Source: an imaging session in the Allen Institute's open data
# One grating, many arrival times: the synaptic input to a neuron in mouse visual cortex

For 28 minutes a mouse watched what was almost always the same grating, once every 0.7 seconds. One neuron in its visual cortex received anything but the same message. A synapse that released glutamate early in each presentation could, moments later, release it as much as 200 milliseconds later in the presentation. Synapses on other branches shifted with it, most by smaller amounts. The pattern jumped about while the mouse moved and glided slowly while it rested. The likeliest cause is the position of the eye, which was not measured here.

The occasional different grating had a large effect too, tripling the visual input to one set of dendrites. That looks like a signal of surprise, but most of it can be explained by which axons happen to contact those dendrites. These observations come from 132 synapses on one targeted neuron, in one session in one mouse.

## The neuron and the experiment

A pyramidal neuron in primary visual cortex collects thousands of excitatory synapses from its neighbours, from the thalamus and from other cortical areas. Its spikes reveal only the outcome of that input. Here the input itself was made visible with iGluSnFR4f, a membrane protein that brightens when glutamate reaches it and is sensitive enough to report single vesicles (Nature Methods, 2025, PMC12904790). The signal shows what axons deliver to the dendrite. It does not show inhibition, or how strongly each synapse moves the cell's voltage.

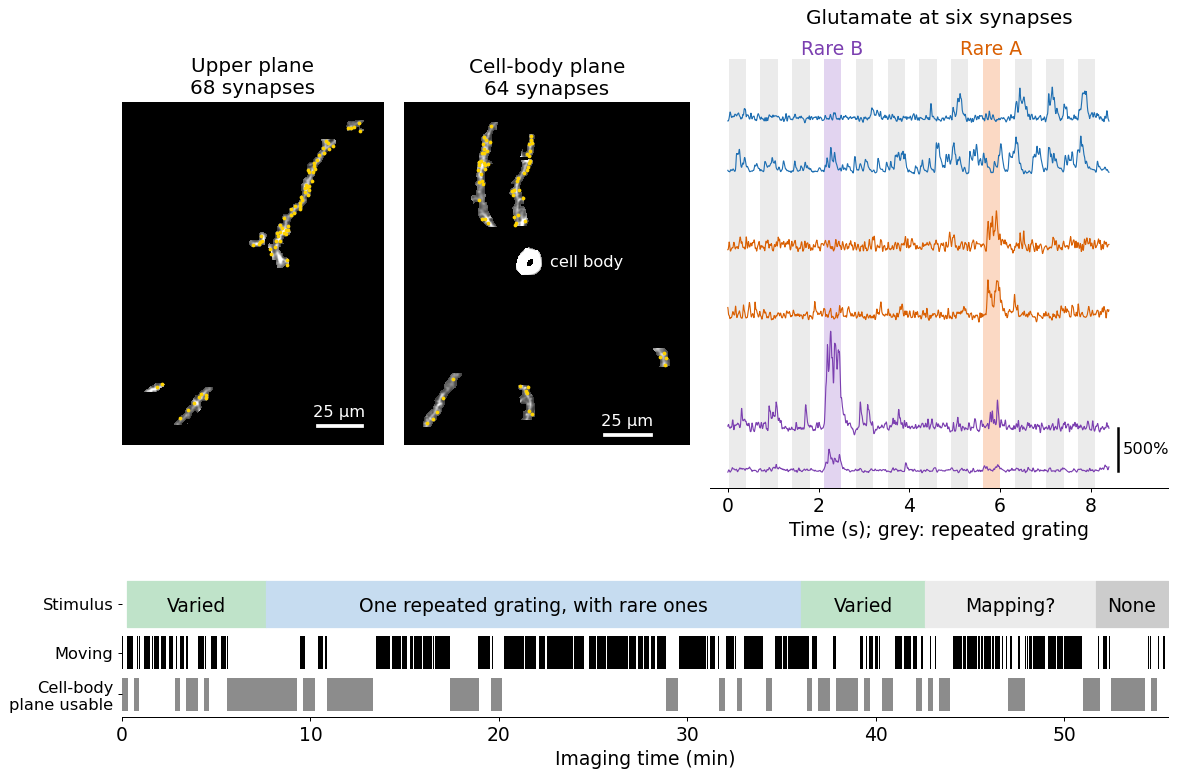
The mouse was a 100-day-old wild-type male, head-fixed on a running disc. A fast two-photon microscope followed strips of dendrite in two planes for 55 minutes, with two interruptions, at roughly 100 to 200 frames per second. The upper plane held 68 release sites, called synapses here, most of them along one branch. The other held the cell body and 64 synapses on surrounding dendrites. It was usable for 37% of the session, mostly while the mouse was still. A red calcium indicator reported on the cell body. The neuron is presumably pyramidal, its layer was not recorded, and all the branches are assumed to be its own.

The session was an oddball experiment, in which a repeated stimulus is occasionally replaced, together with orientation tests and receptive-field mapping. No record of individual stimuli, running or eye position was available, so the sequence is inferred from the synapses. They followed a 700 ms rhythm, steady to within a few tens of milliseconds, with about 400 ms of response and then a gap. Two blocks in which the active synapses changed on every cycle, evidently gratings of varied orientation, flanked a long block of one repeated pattern. The last four minutes fell after the logged end of stimulation and are taken to be stimulus-free.

Times below count from about the start of the response. Response sizes are the rise in fluorescence above its level in the gaps. "Moving" means that the brain showed the sustained jitter expected from running, which it did for 53% of the session.

## Nearly every synapse registers the gratings, but a few dominate

A typical synapse produced a clear glutamate transient about once every two seconds (median 0.47 per second). Each transient roughly tripled the local fluorescence and lasted 28 ms at half height. Smaller releases will have been missed, as will silent synapses, since sites were found by their activity.

The varied gratings raised release at 91 of the 132 synapses and lowered it at 14, although the weakest responses may include glutamate spreading from neighbours. Only seven synapses responded to neither the varied nor the repeated gratings, and those seven released at ordinary rates. Nothing passed the same test once the rhythm had stopped. The upper-plane synapses also kept their rank order of responsiveness between the two varied blocks, half an hour apart (correlation 0.88).

The contributions were very unequal. Seven of the 68 upper-plane synapses supplied 56% of the summed increase evoked by the repeated grating. Another 21 did the reverse and released mainly between presentations, as did only four in the less fully sampled cell-body plane. The 21 averaged 0.32 transients per second during the grating and 0.74 in the gap, against about 0.5 with no stimulus. Their parent cells were probably inhibited by the grating and rebounded when it ended. A stimulus therefore withdraws some excitation from this dendrite while adding more elsewhere.

## Many synapses shift their timing together

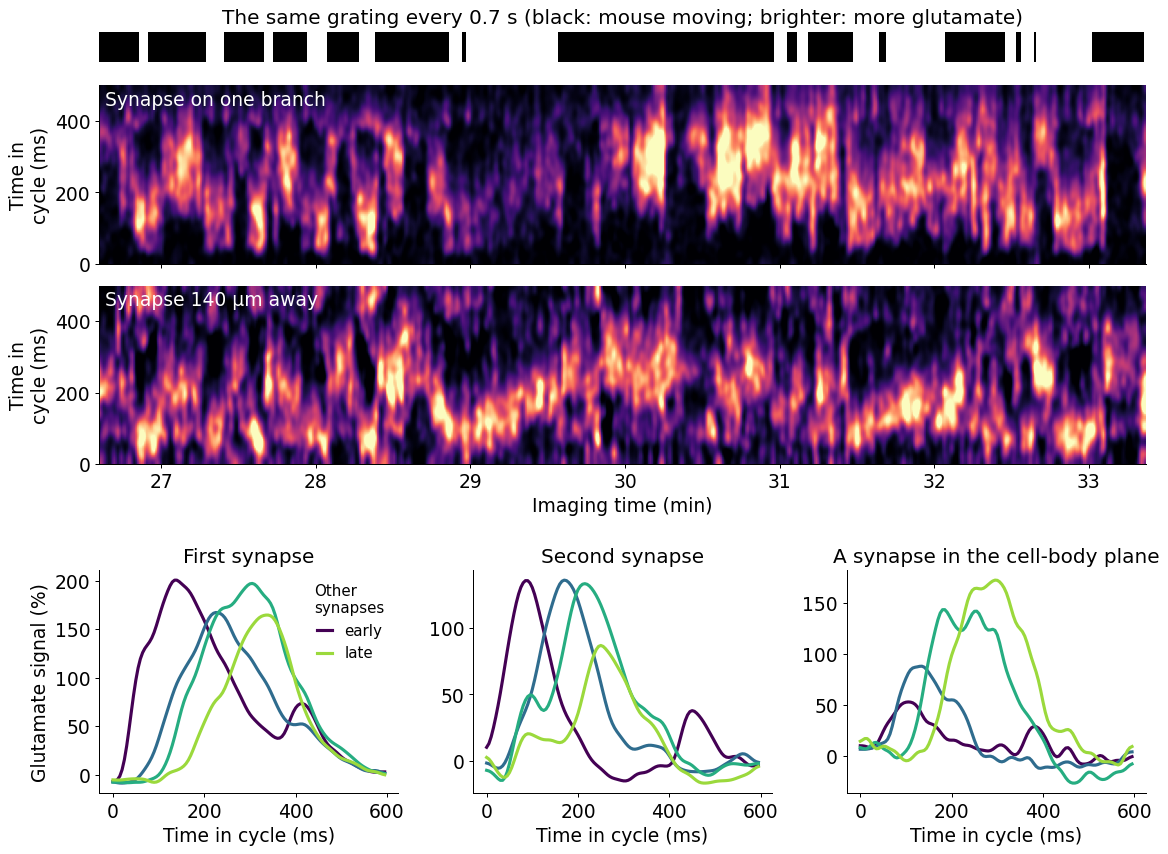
The two wide panels show seven minutes of the repeated grating at two synapses on separate branches, 140 µm apart. A fixed response would form a horizontal band. Instead the bands jump and tilt, often at the same moments.

One shared variable, running from "early" to "late", describes these changes. Its value can be read from distant synapses on the preceding and following presentations and used to predict a given synapse, as in the lower panels. Across its range, the first synapse's peak moved from 135 to 355 ms and the second's from 85 to 250 ms. These are among the largest shifts. The median for a driven synapse was about 50 ms, and no more than a third moved by over 100 ms. Other synapses mainly changed in strength, responding over only part of the range and falling nearly silent for the rest.

The variable affected the time course of 35 of the 36 upper-plane synapses driven by the repeated grating. It also affected 37 of the 48 driven synapses in the cell-body plane, which played no part in defining it. Of these 72 synapses, 64 shifted in the same direction. Most trial-to-trial variation remained unexplained: the variable predicted about 20% of the variance in the first two examples, and under 10% on average in the 14 most strongly driven upper-plane synapses.

The pattern followed behaviour. The resemblance between presentations fell by half in about 4 seconds while the mouse moved, and in roughly 10 seconds while it was still. In 11 of 13 rests lasting 14 seconds or more, the variable crept toward "late". This link argues against a change on the screen, such as a drifting start position of the bars.

A slipping clock cannot explain the shifts either. The pooled response reached half its peak at 35 ms in the earliest state and 190 ms in the late one, yet always ended at roughly 350 to 400 ms, and two strongly driven synapses kept their peaks to within about 10 ms. Nor can displacement of the tissue. Brain position, movement and elapsed time together predicted only about 1% of the variance in the 14 strongest synapses.

Eye position is the natural explanation, though it is untested here. Many visual neurons fire when a bar of the right brightness crosses their receptive field. If the eye turns, the bars of a drifting grating reach every receptive field earlier or later, while the grating still appears and disappears on schedule. For a typical drift of two cycles per second, which this session's records do not confirm, 200 ms is less than half a cycle. Head-fixed mice make saccades averaging about 12 degrees, tied to attempted head turns (Current Biology, 2020, PMC7284311). Saccades would produce the jumps, and a slowly drifting eye the glides. In marmoset visual cortex, a preprint attributes nearly all shared response variability to small eye movements (bioRxiv, 2026, PMC13738441).

If this reading is right, many of the axons reaching this neuron are sensitive to the exact position of the bars, as simple cells and thalamic cells are. It also means that a stimulus which is perfectly predictable on the screen is much less so at the dendrite.

## Rare gratings bring in a different set of synapses

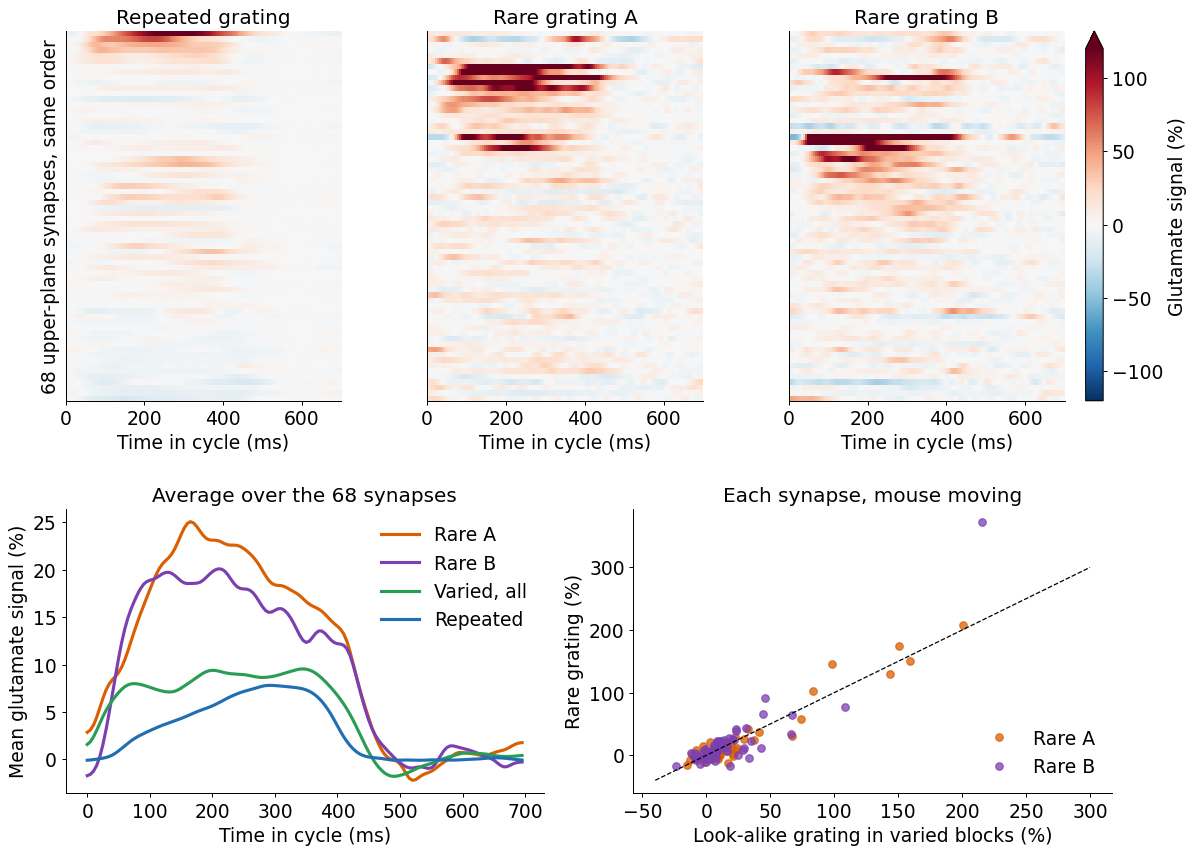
In 68 of the 2,397 cycles of the long block, the usual pattern gave way to one of two others. Pattern A occurred 33 times and pattern B 35 times. These are almost certainly the oddball gratings, although their orientations are unknown. Two separate halves of the synapses agreed on the type in 44 of the 46 cycles that both picked out. In the comparison that follows, each synapse is judged on cycles identified by the other half.

The average upper-plane synapse brightened by 5.3% for the repeated grating, 17.4% for A and 16.5% for B. The rare gratings did not simply amplify the usual input. A synapse's response to the repeated grating said little about its response to either of them (correlations of −0.06 and 0.06). A and B overlapped partly with each other (0.39), as two neighbouring orientations might.

Seventeen synapses brightened by more than 25% for a rare grating, and 14 of those gave less than a fifth of that response to the repeated one. These 14 produced 4.0 transients per second during their preferred rare grating, 0.39 during the repeated grating and 0.46 with no stimulus. Their axons probably come from sharply orientation-tuned cells, which idle through dozens of presentations and then fire a burst.

These few synapses accounted for the whole of the extra input, and one alone for a quarter of it. The remainder, taken together, responded no more to rare gratings than to the repeated one. Two of the selective sites may belong to a neighbouring labelled cell, but without them the rise is still 2.8-fold.

## Selectivity explains most of the apparent surprise

A true surprise signal should be larger when a grating breaks a pattern than when the same grating is one among many. Electrical recordings in mouse visual cortex have found such an enhancement in layers 2 and 3, 150 to 230 ms after stimulus onset (bioRxiv, 2023, PMC10153128).

Here, all 14 of the synapses selective for rare gratings also responded in the varied blocks, where there was no pattern to break. Some cycles in those blocks closely resembled A or B and presumably showed similar gratings. These look-alikes recruited the same synapses in much the same proportions (correlations of 0.96 and 0.90 during movement). They evoked 13 to 19% on average, depending on how resemblance was judged, whereas look-alikes of the repeated grating evoked only 5.5 to 7.6%. The repeated grating thus seems to be a weak stimulus for these dendrites even when it is not repeated.

Some room remains for surprise. With movement matched, the rare gratings evoked 0.95 to 1.3 times the response to their look-alikes. The scatter plot shows a match near the low end, and matches that ignore response strength give about 1.2. The most strongly driven synapses responded 15 to 45% more to the rare gratings, and one did so conspicuously. This could be a small surprise signal or an imperfect match of stimuli. A modest effect of context remains possible, but nothing near threefold.

The advantage of rare gratings also depended on which synapses were sampled. In the 19 rare cycles seen in both planes, the upper plane gave 14.1%, against 5.9% for neighbouring repeats. The cell-body plane gave 11.7% against 9.8%, no reliable difference. A handful of synapses accounts for that contrast, so it does not establish a division of labour between dendrites.

In another 64 cycles the usual pattern largely failed to appear, perhaps because the grating was omitted or halted. No upper-plane synapse announced the failure with a large response. The five that released more than usual were normally suppressed by the grating, and merely came back to around their baseline.

Whether repetition also weakened the input is unclear. The first 20 or so repeats evoked 11%, and the next 85 half as much, as rapid adaptation would predict. But all of them fell within one long rest, and in the next long rest, some 350 presentations in, the response climbed back to 9%. There was no continuing decline: during movement, the three thirds of the block gave 5.0, 4.9 and 5.5%.

## Movement strengthens the visual input

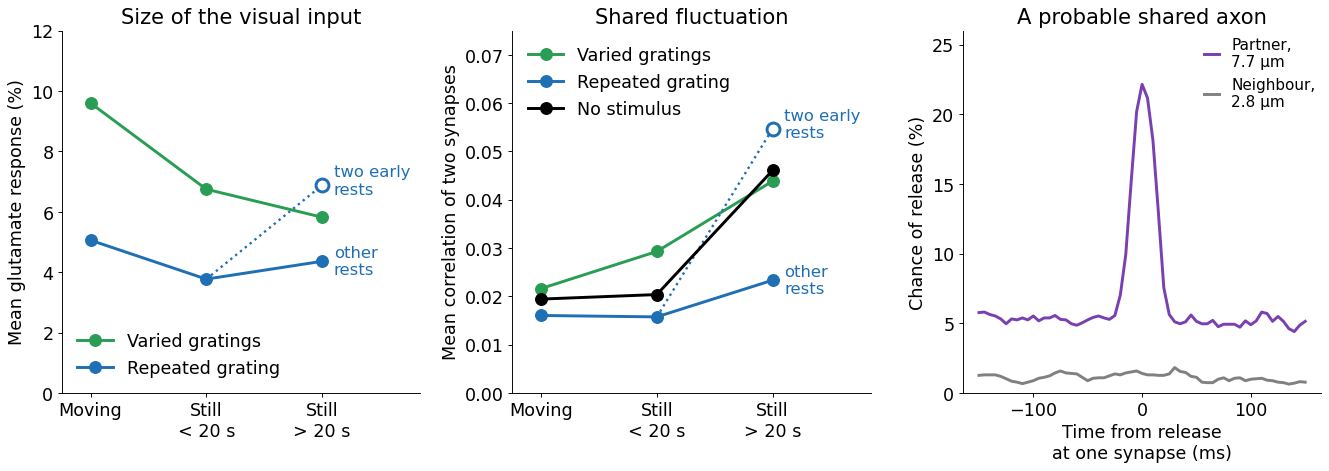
Movement made the response to varied gratings about 1.5 times larger, with factors of 1.7 and 1.4 in the two blocks. Of the 68 upper-plane synapses, 25 gained reliably and 10 lost, while the overall pattern was preserved (correlation 0.91). Running is well known to strengthen visual responses in mouse cortex. Here part of that gain is already present in the glutamate arriving at the cell. Overall release after the gratings had ended did not change reliably with movement, which argues against a simple motion artefact.

The repeated grating mostly followed suit, as the left panel shows. It evoked 5.1% during movement, 3.8% in the first 20 seconds of a rest, and 4.4% later on in seven rests that lasted longer. The exceptions were the two longest rests, each over two minutes and both early in the block, when it evoked 6.9%. The cell-body plane responded nearly twice as strongly in those two rests as in the others, 11.9% against 6.4%.

One guess is that the mouse grew drowsy, relaxing an inhibition that holds down familiar stimuli. Two episodes cannot separate that from time in the block, or from the timing variable, which sat at its late extreme for much of both. That variable alone was associated with mean responses from 3.5 to 6.5%.

## A weak common fluctuation grows during long rests

With no stimulus, the median synapse still produced 0.38 transients per second. Any two synapses were nearly independent, but their small shared component depended on state, as the middle panel shows. Over 100 ms intervals, the mean correlation between synapses more than 5 µm apart was about 0.02 during movement and little more in early rest. After 20 seconds of stillness it averaged about 0.045. The rise appeared with varied gratings, with the repeated grating and with no stimulus, and it held when only discrete transients were counted. It came chiefly from a few long rests: with the repeated grating, the correlation was 0.055 in the two early rests and 0.023 in the others. It probably reflects the surrounding cortex settling into the synchronized activity of quiet wakefulness.

This fluctuation reached all the imaged dendrites. Without a stimulus, pairs in different planes were as correlated as pairs within the upper plane (0.039 and 0.040). Weak correlations add up, and the summed inputs to the two planes correlated at 0.65. Spontaneous activity carried only a faint trace of the visual groupings: distant pairs that responded alike to gratings tended to fluctuate together, with a correlation of 0.17 between the two measures, above any shuffle.

The cell body appeared to respond to widespread surges of input. It produced 28 clear calcium transients in 21 usable minutes. In the 200 ms before 26 of these peaked, glutamate on the surrounding dendrites was higher than at the same point in neighbouring cycles, on average by 12% of baseline fluorescence. The upper plane showed a similar rise of 9%. However, 27 of the transients came in the first 13 minutes. Either the cell fell quiet or its calcium signal deteriorated, so its own response to the oddballs remains unknown.

## Neighbours share little, unless they share an axon

Synapses with similar responses were not detectably clustered. Responses to varied gratings correlated at 0.046 for synapses 3 to 10 µm apart and 0.035 for those more than 20 µm apart, a difference within chance. Pairs closer than 2 µm were more alike (0.20), but at that distance spreading glutamate and optical blur could be responsible.

One pair, 7.7 µm apart, was a striking exception, shown in the right panel above. When one synapse released, its partner did so within 10 ms on 22% of some 2,900 occasions, compared with 5% in an equal window 70 ms away. A much closer neighbour showed no such peak, which argues against spillover. The partners had nearly identical visual responses (correlation 0.88), and their coincidences persisted after the gratings ended. Most likely one axon makes both contacts, with each releasing unreliably or too weakly to be detected on many spikes. Several pairs spanning the planes showed weaker but similarly sharp coincidences, and are candidates for the same arrangement.

The picture from this one neuron is of a dendrite contacted by intermingled, selective axons, only a few of which are strongly active for any grating. The stimulus determines which few, and behavioural state changes their strength and synchrony. A third influence, probably gaze, shifts when many of them release. Before a change in such a neuron's response is credited to expectation, all three need to be taken into account.

